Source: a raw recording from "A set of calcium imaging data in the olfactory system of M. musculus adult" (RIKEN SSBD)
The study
The authors use in vivo two-photon GCaMP imaging in adult mice to record sensory neurons, their axon terminals in olfactory bulb glomeruli, and mitral/tufted cells, comparing activity during nasal airflow and during odors at several dilutions.

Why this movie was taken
It is one of many recordings in that collection, here with an increase in nasal airflow (rates unknown) as the stimulus; another trial in the record used amyl acetate. The field is olfactory bulb glomeruli; that the signal comes from mitral/tufted cell dendrites is inferred. GCaMP variant is not recorded. Artificial sniffing ran at one cycle per 0.6 s (inferred). Stimulus times are not recorded; onset at about 43 s is inferred from signal timing in sampled trials of the series, and no end time is given. Both panels show the same 485 x 24 µm strip. Top: gray fluorescence, fixed contrast. Bottom: dF/F against the mean of 36-41 s, blurred: black no change, red +30%, yellow +80%, white +150% or more, blue -25%, cyan -50%. Frames are 0.105 s apart, each the mean of 3 scans, covering 36.0 to 63.9 s of a 70 s recording. Motion and bleaching are not corrected.

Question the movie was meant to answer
Does calcium signal in this strip change when nasal airflow is increased, and if so when, where and in which direction?

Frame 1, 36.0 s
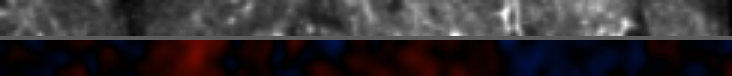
This strip crosses the glomerular layer of the olfactory bulb, where axons from sensory neurons expressing the same odorant receptor converge and release glutamate onto the apical tufts of mitral and tufted cells. The GCaMP signal probably comes from those tufts, where calcium enters through voltage-gated channels and NMDA receptors as the cells are excited, while periglomerular and other local interneurons restrain them. The grainy, bright neuropil fits packed dendritic branches, and the dark gaps are probably borders between glomeruli or blood vessels.

In other work, many olfactory sensory neurons respond to air pressure as well as odorants, through the same cAMP cascade, and airflow alone evokes axonal responses in about half of glomeruli, with amplitudes that differ between them [PMC13116878]. The experiment asks whether stronger flow raises calcium, lowers it through inhibition, or does each in different glomeruli.

For now the network is in its baseline state, before the inferred onset near 43 s, with artificial sniffing probably still pacing it. Activity is uneven but modest: one patch beyond a dark gap sits only about 10% above its own mean, a broader central region is raised by a few percent, and the tissue beside the brightest processes is slightly below. Since this frame belongs to the reference period, these differences probably reflect spontaneous or sniff-locked fluctuation, though slight tissue movement could contribute.

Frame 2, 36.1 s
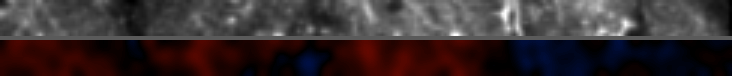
The glomerular network is still at baseline, but calcium has risen slightly in much of it. The tissue before the first dark gap and much of the central neuropil now sit about 6-7% above their own means, while the patch just beyond that gap has lost only a couple of percent and stays raised. The patch no longer stands out chiefly because its neighbours have caught up with it, so its glomerulus may simply be a little ahead of theirs, although one 0.1 s step is too short to separate such a lead from noise.

The broad rise could be mitral and tufted tufts receiving shared input from one artificial sniff, since 0.1 s is about a sixth of a cycle, but only a repeat every 0.6 s or so would support this. The neuropil around and beyond the brightest processes stays slightly below its mean, so the strip is not changing uniformly. With stronger airflow not expected until about 43 s, these differences mark the variability a real response must exceed.

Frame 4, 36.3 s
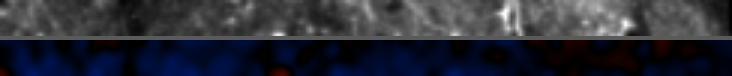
The network is still at baseline, but most of the strip has swung together from slightly above its mean to slightly below it, by roughly 10-20% at most, in about 0.2 s. The central neuropil stayed raised longest, while tissue on both sides of the first dark gap was already fading a frame earlier. A graded fall shared across presumed glomerular borders is less like independent pixel noise, and could be mitral and tufted tufts clearing calcium together after one artificial sniff.

However, the neuropil beyond the brightest processes went the other way, from slightly below its mean to around or just above it. That could mean glomeruli at different sniff phases, but opposite shifts also fit slight tilting or a change in focus as the brain pulses with heartbeat or breathing. The fall is also quick for GCaMP, though a fast variant might allow it. Less than one sniff cycle has passed, so rhythmic drive remains untested.

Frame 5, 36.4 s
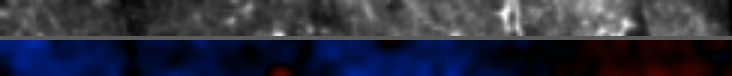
The glomerular network is still at baseline, and the opposing drift has grown. The neuropil before the first dark gap and across the centre has sunk further, to about 7-9% below its mean, and tissue just beyond that gap has levelled off near 5% below. The neuropil beyond the brightest processes has risen by only 1-2% above its mean, and that beyond the last dark gap by about 3%. The central decline has now run for about 0.3 s, which fits GCaMP dimming as tufts clear calcium between artificial sniffs better than my earlier worry about its speed allowed.

Because neighbouring regions move in opposite directions, a change in illumination of the whole strip cannot explain the fall. The first dark gap stays near its own mean, but it holds so little signal that it is a weak control. Glomeruli at different sniff phases could produce this split, but so could slight tilting of the brain. A bright spot cut by the strip's edge stays raised while its surroundings dim, which hints at tissue shifting in or out of view. A reversal near 36.6 s would favour a rhythm, but breathing movement could share it.

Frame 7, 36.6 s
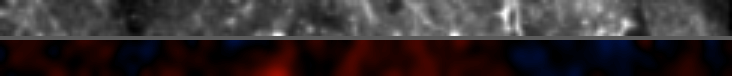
The glomerular network is still at baseline, but the reversal that a sniff rhythm predicted has arrived on time. Within about 0.2 s, neuropil that was 5-9% below its mean has risen to about 2-5% above it, first between the first dark gap and the edge-cut bright spot, then before that gap and across the centre. The centre was also raised at 36.0 s, so its return fits one 0.6 s cycle, with a new artificial sniff probably exciting mitral and tufted tufts and letting calcium in faster than it was cleared.

The neuropil just beyond the brightest processes moved the opposite way, from about its mean to 1-2% below. Glomeruli at different sniff phases could do this, but so could breathing-linked tilt of the brain, which the timing cannot exclude. The edge-cut spot did not dim with its neighbours but brightened further as they recovered, so local movement may add to its signal. One cycle is suggestive only, and these swings set the noise floor for the airflow response.

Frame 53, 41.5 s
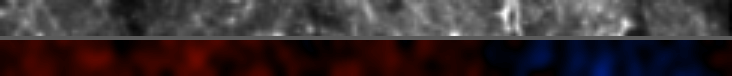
The glomerular network is still in its baseline rhythm, with no lasting rise or fall after about eight expected sniff cycles. Just before this frame, the neuropil before the first dark gap and across the centre sank to about 8-11% below its mean, then rose to about 4-7% above it within 0.2-0.3 s. Tissue just beyond that gap recovered first, as it did at 36.6 s. Across these cycles the rhythm holds a 0.60 s period, with the tissue beyond the gap leading its neighbours by a little under 0.1 s. Such repeatable timing strengthens the case for a cyclic process, probably sniff-paced excitation of mitral and tufted tufts followed by calcium clearance, with glomeruli differing in phase.

The neuropil beyond the brightest processes again runs nearly opposite, but its swing is only about 2% either side of its mean. In other work, artificial sniffing uncouples nasal airflow from the animal's own breathing [PMC3027679]; if that holds here, an opposition locked to the sniff clock is hard to blame on breathing, though pressure-linked tissue movement is not excluded. The edge-cut spot has lost its earlier excess, probably because it moved partly out of view. An airflow response must outlast or exceed this oscillation.

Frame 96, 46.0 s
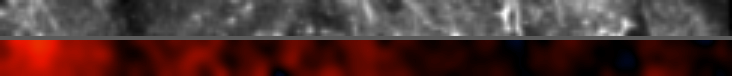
The glomeruli have responded to what is probably the stronger airflow: calcium jumped abruptly near 43.7 s and is already draining. Tissue just beyond the first dark gap rose first, and within about 0.3 s both flanks of that gap reached 45-50% above their means (up to about 70% in the most active tufts), while the centre climbed to nearly 40% by 44.5 s. The centre has since given up most of that gain, cycling between about 2% and 20%. Both flanks still swing between about 12-15% and 35% and no longer sink below their means. The sniff-rate rhythm persists on this raised floor, with tissue just beyond the gap still rising and fading first.

Airflow probably excites pressure-sensitive sensory neurons in the nose, whose axons release glutamate that reloads mitral and tufted tufts before calcium from the last sniff clears. Neuropil just beyond the brightest processes stays within a few percent of baseline throughout, so its glomeruli probably receive weaker drive or more inhibition, and a distinct suppression is not evident. Tissue beyond the last dark gap gains at most about 10%, having crept up slightly before the jump, so its response is uncertain. Structures keep their places, and the silent neuropil argues against a focus shift of the whole strip.

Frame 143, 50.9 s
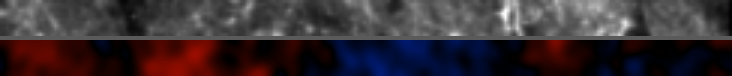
The airflow response has narrowed to the glomeruli flanking the first dark gap, while the central neuropil has given up its gain. Averaged over a sniff, the centre fell from about 9% above baseline to 3% by 48 s and to zero by 50 s. Before the gap, calcium signal still peaks near 25% above its mean, but each trough now falls to about 7%, so the raised floor is partly draining. Just beyond the gap, tufts keep cycling between roughly 7% and 24%, still rising a little under 0.1 s ahead of their neighbours.

The centre swings from about 5% above its mean to 6% below, much as it did at baseline, so its dips are not clear evidence of suppression. Falling drive probably explains its return: sensory neurons adapt to sustained stimulation, and in other work habituation of glomerular odor responses after prolonged stimulation arose mainly in the periphery [PMC4585128], although local interneurons can also dampen transmitter release from their axons. A reduced airflow is less likely, because the flanking glomeruli stay raised through whole cycles. The neuropil beyond the brightest processes still runs nearly opposite around baseline by a few percent, which leaves movement possible, though movement alone would not readily hold the flanking glomeruli up.

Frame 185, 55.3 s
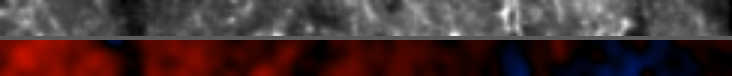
The airflow response in the glomeruli flanking the first dark gap is still draining, leaving mostly the sniff-rate rhythm. Before the gap, calcium signal now peaks near 17-20% above its mean and sinks almost to baseline, so each cycle is slightly larger than before the stimulus but centred about 10% higher. Just beyond the gap, the sniff-averaged gain held near 15% until about 53 s and has since fallen to about 6%. Tufts there reach only about 12%, dip slightly below their mean, and still recover a little under 0.1 s earlier.

Mitral and tufted tufts can apparently now clear most of each sniff's calcium before the next arrives. Adapting sensory neurons and presynaptic inhibition could explain this, as could reduced airflow.

The centre swings roughly 7% either side of its mean, so its present rise is only sniff phase. The neuropil just beyond the brightest processes still peaks as the others dip, while tissue nearer the last dark gap averages only 2-4% low. So small a deficit could be weak inhibition, but bleaching or focus drift would serve as well.

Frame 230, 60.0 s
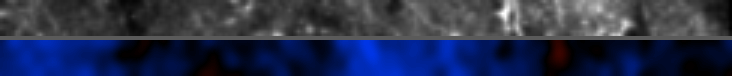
The airflow response has ended in an undershoot that began abruptly near 56.0 s, probably because the extra airflow was reduced or stopped. The centre fell first, from around baseline to 16% below it by 56.3 s. The tissue before the gap dropped below baseline about 0.1 s later, and the tufts just beyond the gap followed about 0.3 s after that. Since then, through every sniff cycle, the centre has run about 10-25% below its pre-stimulus mean and the tissue before the gap about 8-20% below, while tufts just beyond the gap hover from baseline to about 10% below. The rhythm survives, with those tufts still recovering a little under 0.1 s early, but its swings are about a third smaller than at baseline and in the two most affected regions even its peaks miss baseline.

Adapted sensory neurons and lingering local inhibition could weaken each sniff's excitation once the extra flow is gone. The reference mean includes ordinary sniff-driven calcium, so losing some of that drive can itself produce a deficit. Neuropil beyond the brightest processes did not step at 56 s and drifted only about 3% down later, so uniform bleaching fits poorly, although slightly altered outlines of those processes leave local focus drift possible. Unlike the centre's earlier dips, this deficit outlasts the rhythm.

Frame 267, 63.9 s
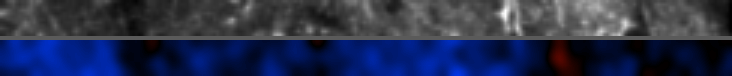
The glomeruli before the first dark gap and across the centre are still in the undershoot about 4 s later, so it is a sustained lower state rather than one weak sniff. Before the gap, calcium signal cycles from about 7-8% to 17% below its pre-stimulus mean, with no recovery in its average. The centre has recovered part of its loss, its sniff-averaged deficit shrinking from about 19% to 13%. In one of the last cycles it falls about 20% below, then climbs within about 0.2 s to only 5% below. The centre's swings are therefore growing back toward baseline size, while those before the gap remain about a third smaller.

Each sniff can probably excite the central tufts strongly again, but from a lower calcium floor. Reduced tonic input or lingering inhibition could cause this, while slow bleaching or focus drift could add to it. Tufts just beyond the gap stay nearer baseline and still recover first. A narrow patch beyond the brightest processes remains about 5-10% high at nearly every sniff phase, as it has since about 46 s, well before the undershoot, which suggests a displaced process rather than excitation. No full recovery is seen by the movie's end.

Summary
In glomeruli, sensory axons excite mitral and tufted tufts, the probable source of this GCaMP signal, while local interneurons restrain them. Before stimulation, calcium cycled every 0.60 s, about 5-8% either side of its mean, probably paced by artificial sniffing.

Calcium rose abruptly near 43.7 s. Within about 0.3 s it reached 45-50% above baseline on both flanks of the first dark gap, and the centre reached nearly 40% by 44.5 s (over 55% in its most active tufts). The centre then faded with a time constant near 1.5 s, was almost back by about 47 s, and oscillated near baseline until about 55.5 s. The flanks decayed over 4-5 s toward a small plateau, and before the gap sniff-averaged calcium was still about 10% up at 55.3 s.

Near 56.0 s the centre dropped to almost 20% below baseline within about a second, followed by the tissue before the gap (about 13% below) and just beyond it (about 5% below), probably because airflow fell. The centre's earlier fading, while its neighbours stayed raised, is therefore better explained by adaptation or inhibition. The centre's undershoot lessened to about 13% by the end; the tissue before the gap did not recover. The sniff rhythm continued throughout, weaker by about a third after 56 s and partly restored in the centre.

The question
Yes, largely answered. Calcium signal changes sharply, first upward near 43.7 s and then downward near 56.0 s, in the glomeruli flanking the first gap and across the centre. Neuropil just beyond the brightest processes stays within a few percent of baseline through both steps. Tissue beyond the last dark gap rises by at most about 10% and is back by about 48.7 s, but it had begun to creep up before the onset, so its response is doubtful.

The silent neuropil and steady structures argue against bleaching or a focus shift of the whole strip, though local focus changes remain possible. In an amyl acetate trial of what looks like the same field, signal also steps up near 43.7 s and down between 55.5 and 56.5 s, which supports a stimulus window of about 12 s. There the strongest response is beyond the last dark gap and the tissue flanking the first gap shows none, so the flanking response here belongs to this trial's stimulus. With one trial of each, inferred timing and unknown rates, airflow is a likely but unproven cause.

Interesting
1. Adaptation differs between glomeruli: the centre was almost back at baseline by about 47 s, while its neighbours stayed raised beyond 53 s. Receptor-specific adaptation or differing presynaptic inhibition could explain this; in other work habituation to odor was mainly peripheral [PMC4585128]. Fairly sure of the difference, less of its cause; imaging axon terminals and tufts together, with GABA-B blockade, would separate them.

2. The centre seemed adapted by 47 s, yet dropped well below baseline near 56.0 s. Continued airflow drive balanced by adaptation or inhibition would unmask such a deficit when flow falls, letting glomeruli signal flow changes in both directions. The centre also dipped after the odor trial, but only to about 7% below, and the sniff swings before the gap hardly shrank there. Sure of the drop, which is no faster than the fall within an ordinary sniff, but less of its cause. Logged flow steps of varied length, with a calcium-insensitive reference fluorophore, would test it.

3. Tufts just beyond the first gap rise a little under 0.1 s before their neighbours, before, during and after the response and also in the odor trial, while the neuropil beyond the brightest processes runs nearly opposite by about 2%. Stable phase with changed amplitude matches other work on stronger nasal flow, as reviewed in [PMC12506969]. Glomeruli may have distinct sniff phases. The lead is convincing; the opposition repeats at baseline in both trials but is small enough to be movement. Changing sniff rate independently of breathing, with faster imaging, would distinguish them.

